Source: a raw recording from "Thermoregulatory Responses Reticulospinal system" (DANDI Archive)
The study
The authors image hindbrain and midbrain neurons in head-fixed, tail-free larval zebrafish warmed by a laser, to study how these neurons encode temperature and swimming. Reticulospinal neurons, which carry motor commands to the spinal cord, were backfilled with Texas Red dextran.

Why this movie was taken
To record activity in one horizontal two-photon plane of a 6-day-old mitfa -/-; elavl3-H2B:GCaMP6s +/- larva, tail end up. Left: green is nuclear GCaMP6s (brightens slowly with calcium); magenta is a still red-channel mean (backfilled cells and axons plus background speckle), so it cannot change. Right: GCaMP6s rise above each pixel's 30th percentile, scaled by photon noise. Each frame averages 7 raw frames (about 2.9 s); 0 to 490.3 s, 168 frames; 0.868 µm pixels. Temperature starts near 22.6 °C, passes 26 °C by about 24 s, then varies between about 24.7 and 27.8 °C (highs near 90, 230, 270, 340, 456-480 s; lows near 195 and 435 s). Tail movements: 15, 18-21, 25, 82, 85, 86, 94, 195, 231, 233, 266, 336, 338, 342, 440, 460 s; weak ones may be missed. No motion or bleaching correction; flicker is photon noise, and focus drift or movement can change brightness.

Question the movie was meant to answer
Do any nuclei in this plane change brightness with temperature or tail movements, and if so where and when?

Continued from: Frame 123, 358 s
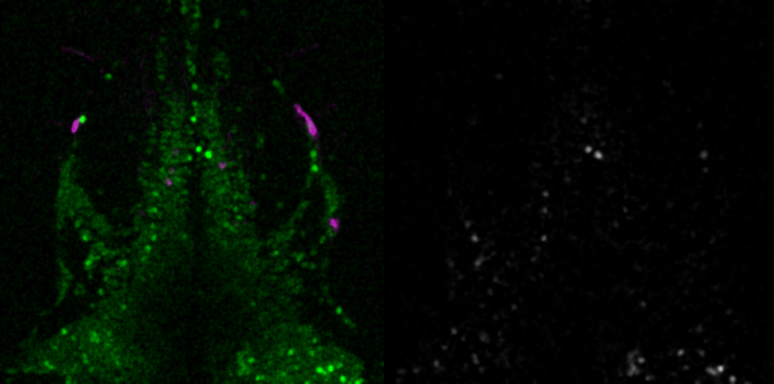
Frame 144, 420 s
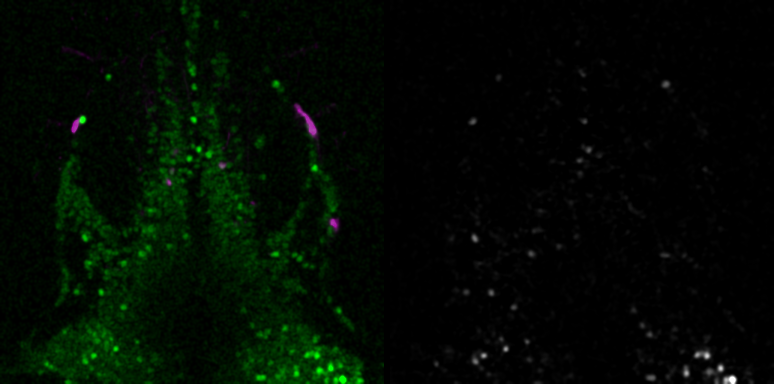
With no recorded tail movement for this whole minute, the hindbrain shows no broad two-sided recruitment, which strengthens the link between that pattern and swimming. Small groups still take turns. The midline pair, raised since the 338 s swim, keeps its level through about 384 s, then fades by 399 s. Nuclear calcium clears within seconds, so these two cells probably kept firing for about 45 s. One medial-edge nucleus and a more rostral lateral one are bright at 388 s but dim by 399 s, consistent with brief local firing and calcium clearance.

A nucleus beside backfilled material brightens to 379 s and fades by 388 s, while its near neighbour lingers to 411 s. The fish is probably cooling toward its 435 s low, so a simple warmth response is unlikely. Of the two isolated caudolateral nuclei that rose together at 329 s, one is raised from 417 s and its partner only weakly at 420 s, so any shared input is loose.

Rostrally, a compact group flares at 399 s and weakens, while the opposite far-lateral cluster builds from 399 s and is strongest at 420 s. Cooling might contribute, but the staggered timing favours local bursts.

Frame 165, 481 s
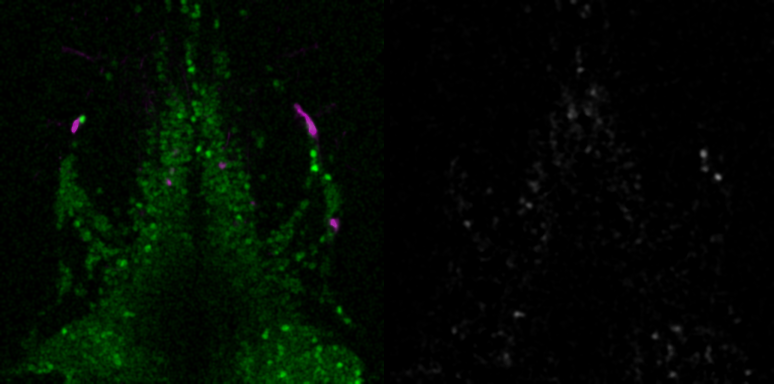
The hindbrain answers both remaining swims, weakly at 440 s and more broadly at 460 s. After the 440 s movement a small set responds: two nuclei flanking the midline on opposite sides begin to rise in the smeared 440 s frame and are very bright at 443 s, with lateral-edge nuclei on both sides and the midline pair. The flanking pair falls by about half at 446 s, as clearing calcium would. It also rose after the 195 s swim, the other one near a temperature low, so cool water or swim type may choose these cells. At 461 s the usual set returns: the midline pair, scattered medial nuclei, two isolated neuropil cells and lateral nuclei. Most decay by 470 s at the usual pace, while the margin nucleus beside the medial row climbs to a peak at 473 s.

Nuclei at the outer edges of both medial columns flare at 429 s without a recorded swim. Beside the backfilled material, one nucleus rises from 449 s, before the swim, and another after it; both are raised at 481 s, through the warm 456-480 s period. A link to warmth is possible, though the first also rose during cooling at 379 s. Caudal medial neurons on both sides brighten at 470 s and partly persist.

Rostrally, the far-lateral burst decays by 440 s, and the swim-linked medial group returns at 461 s.

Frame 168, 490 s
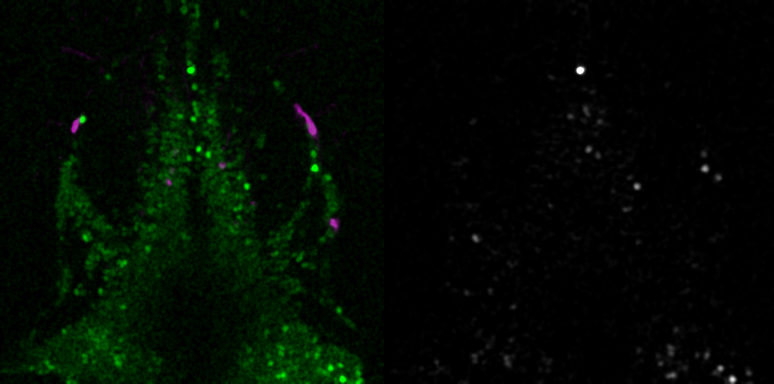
A single neuron on the caudal midline starts firing strongly with no tail movement recorded since 460 s. Its nucleus brightens from faint at 481 s through 487 s and stays bright to 490 s while its neighbours stay dim. That steady, isolated build-up fits calcium accumulating during local firing better than a swim response, though late warmth could contribute.

The caudal medial neurons raised at 470 s mostly fade, so they do not follow warmth steadily. Beside the backfilled material, the nuclei change independently, one strengthening by 490 s as its neighbours weaken. They therefore do not act as one group, which makes a warmth link less secure. The column-edge nucleus beside the medial row, which had faded by 476 s, brightens again by 490 s with one modest dip, so it can become active without a swim. The nucleus at the rostral border of the neuropil also returns from 487 s.

Rostral neurons burst on one side from 484 s, and a cluster opposite follows briefly at 487 s. Overall, broad hindbrain recruitment follows nearly every swim, while no nucleus shows convincing temperature tracking.

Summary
Larval hindbrain circuits combine sensory input with motor drive, and nuclear GCaMP6s reports their firing as slow calcium rises. In this fish, hindbrain neurons rested near baseline between short episodes of recruitment on both sides after recorded tail movements: around 18-29, 85-97, 197, 232-238, 267-270, 338-346 and 461-464 s, with a small one at 443 s. A medial group of rostral neurons joined them. Largely the same nuclei returned each time (correlation between episodes 0.54-0.87), except at 197 and 443 s. Motor drive, sensory feedback or arousal could produce them. After the last movement the signal roughly halved per 2.9 s frame, as expected for H2B-GCaMP6s (decay 3.5-4.1 s, PMC8154985), and no more nuclei dimmed than in quiet periods. Depth shifts therefore add little, apart from brief 1 µm displacements at 197 and 232 s and perhaps some of the 346 s loss.

A few neurons outlasted the swims, notably a nucleus at the margin of one medial row and a midline pair. Between swims, small groups fired in turn, including a second midline pair (103-185 s) and a single caudal midline neuron (484-490 s). Other rostral neurons, probably midbrain, burst in local groups without a recorded swim. Tectal assemblies in other larvae do this spontaneously, even without eyes (PMC6021757).

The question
For tail movements, yes. Of 297 measured hindbrain nuclei, 29 rose in at least six of the seven main episodes, as did 11 of 123 rostral ones; they lie in the medial columns, the lateral edges, the neuropil and the medial rostral field. Every recorded swim, or cluster of swims, was followed by some recruitment: the 25 s movement prolonged the first episode and the 440 s one drew a small response at 443 s. Recruitment near the 195 s temperature low, and quiet at 335 s while warm, argue against heat as the common cause.

For temperature, no nucleus is convincing. Away from swims, 7 nuclei correlated above 0.4 with temperature, against up to 12 when the trace was shifted in time. A few medial rostral nuclei on one side followed it loosely, within that chance range. Nuclei beside the backfilled material rose in both warm and cooling periods. Nine minutes of slow waves may be too short to reveal weak coding, and with few backfilled somata in this plane, reticulospinal responses remain untested.

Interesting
1. Some cells stay active long after a swim. The margin nucleus outlasts its neighbouring row after most bouts, by up to about 30 s, and the midline pair switches on with swims and stays on for about 50, 30 and 45 s (from 18, 82 and 338 s). They may hold a motor or arousal state; the anterior hindbrain turning circuit also keeps activity for about 10 s (PMC10171858). Confidence is moderate: the pair's joint fluctuations are not shared by neighbours, so drift is unlikely, but not every swim triggers them. Faster imaging with tail angle, then ablating one cell, would test it.

2. The 195 s swim recruited a different set. In the other main episodes the medial field was stronger on one side; here the balance reversed, the usual medial row stayed quiet, and two nuclei flanking the midline rose. Those two responded most strongly of all to the 440 s swim, also near a temperature low. Turn direction or cool-water state might select them. Confidence is low, from two bouts. Evoking left and right swims at clamped temperatures, with a stable second fluorophore to correct movement, would test it.

3. A far-lateral rostral assembly was active at 0-6, 38-75, 85-90 and 103-135 s, then stayed silent, while two close neighbours kept bursting to 490 s. The assembly may have shut down, or the plane may have drifted out of it. I am confident of the change, less of its cause. Volumetric imaging at constant temperature in darkness would separate these.

